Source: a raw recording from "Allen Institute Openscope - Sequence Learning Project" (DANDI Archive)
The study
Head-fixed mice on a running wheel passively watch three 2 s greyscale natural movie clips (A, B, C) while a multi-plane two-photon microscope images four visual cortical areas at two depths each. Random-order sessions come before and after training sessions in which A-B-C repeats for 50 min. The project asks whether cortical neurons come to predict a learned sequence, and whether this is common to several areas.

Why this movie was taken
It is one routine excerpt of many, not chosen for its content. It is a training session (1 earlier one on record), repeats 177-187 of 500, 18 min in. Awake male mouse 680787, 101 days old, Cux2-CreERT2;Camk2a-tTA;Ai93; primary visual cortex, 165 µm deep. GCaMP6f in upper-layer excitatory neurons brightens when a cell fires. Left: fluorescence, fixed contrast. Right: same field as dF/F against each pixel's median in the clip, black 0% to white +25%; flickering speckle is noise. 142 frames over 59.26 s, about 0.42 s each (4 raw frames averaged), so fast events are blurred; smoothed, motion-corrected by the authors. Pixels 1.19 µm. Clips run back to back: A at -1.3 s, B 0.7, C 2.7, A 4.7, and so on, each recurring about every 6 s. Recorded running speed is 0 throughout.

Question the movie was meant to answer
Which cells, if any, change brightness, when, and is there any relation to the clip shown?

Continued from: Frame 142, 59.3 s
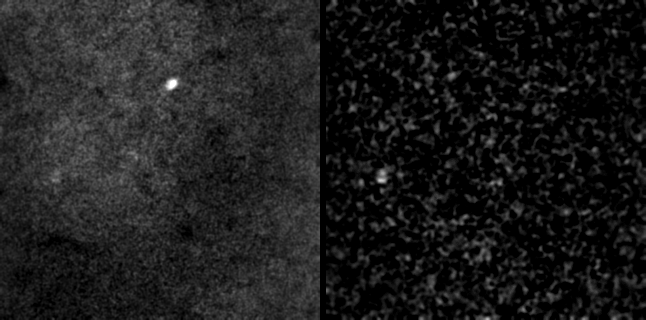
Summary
In mouse V1, layer 2/3 excitatory neurons combine thalamic drive relayed largely through layer 4 with recurrent and feedback input, while inhibition is known to keep firing sparse. Spikes admit calcium, which GCaMP6f reports as a brief brightening. Here, with the mouse stationary, activity stayed sparse for 59 s: usually zero to two somata were bright, most for only one to three frames. Yet the turns were not random: the same few neurons came back at the same moment of the 6 s cycle, with bursts of very different strength and some failures. Several cells coincided at 12.2, 18.1 and 23.5 s, all in clip A. In the last 12 s most of the locked cells failed or responded weakly.

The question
Yes, cells change, and there is a clear relation to the clip. An early-A neuron fired 0.3-1.1 s into A at 5.5, 11.8, 17.7, 23.5 and 41.6 s (five of nine A clips, plus one burst at 18.9 s). A late-A neuron fired around the A-to-B switch at 12.6, 18.9, 30.7, 37.0 and 42.9 s (five of nine). A late-B neuron fired 1.6-2.0 s into B at 8.4, 20.6, 26.5, 32.8, 38.7 and 50.4 s, and weakly at 44.6 s. Others repeated early in C (9.2, 21.4, 33.6, 51.3 s) or at its end (22.7, 28.6, 46.7 s). Of the 30 most active sites, about half were locked to the true 6 s cycle and none to seven other periods tested. Locking with variable gain matches V1 elsewhere, where natural movies evoke brief, well-timed spiking episodes whose strength changes between repeats [PMC8397750]. A fixed order alone cannot separate tuning from prediction.

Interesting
1. Locking looks mainly sensory. In one excerpt of the same field five days earlier, before training and in random order, the cell at the late-A neuron's place fired around the end of A on three of five presentations, twice before grey and once before B. The cell at the late-B neuron's place fired late in B, including before grey. So neither timing needs the learned next clip; training could still change strength. Compare their response rates across all repeats and sessions.

2. Diffuse dF/F was locked to the clip, dipping around the A-to-B switch and peaking 1-1.5 s into B. In the random-order excerpt it also rose within about 0.5 s of B onset and fell on grey. Shared neuropil drive fits; screen light remains possible. The field's fixed structure stayed equally sharp, so focus is an unlikely cause. Compare with clip luminance and the other planes.

3. The persistently bright body is a neuron: five days earlier it brightened together with its dendrites. Here it showed no clear transient, so it was probably silent, with high resting calcium or heavy expression. A long trace would show whether its firing is clip-linked.

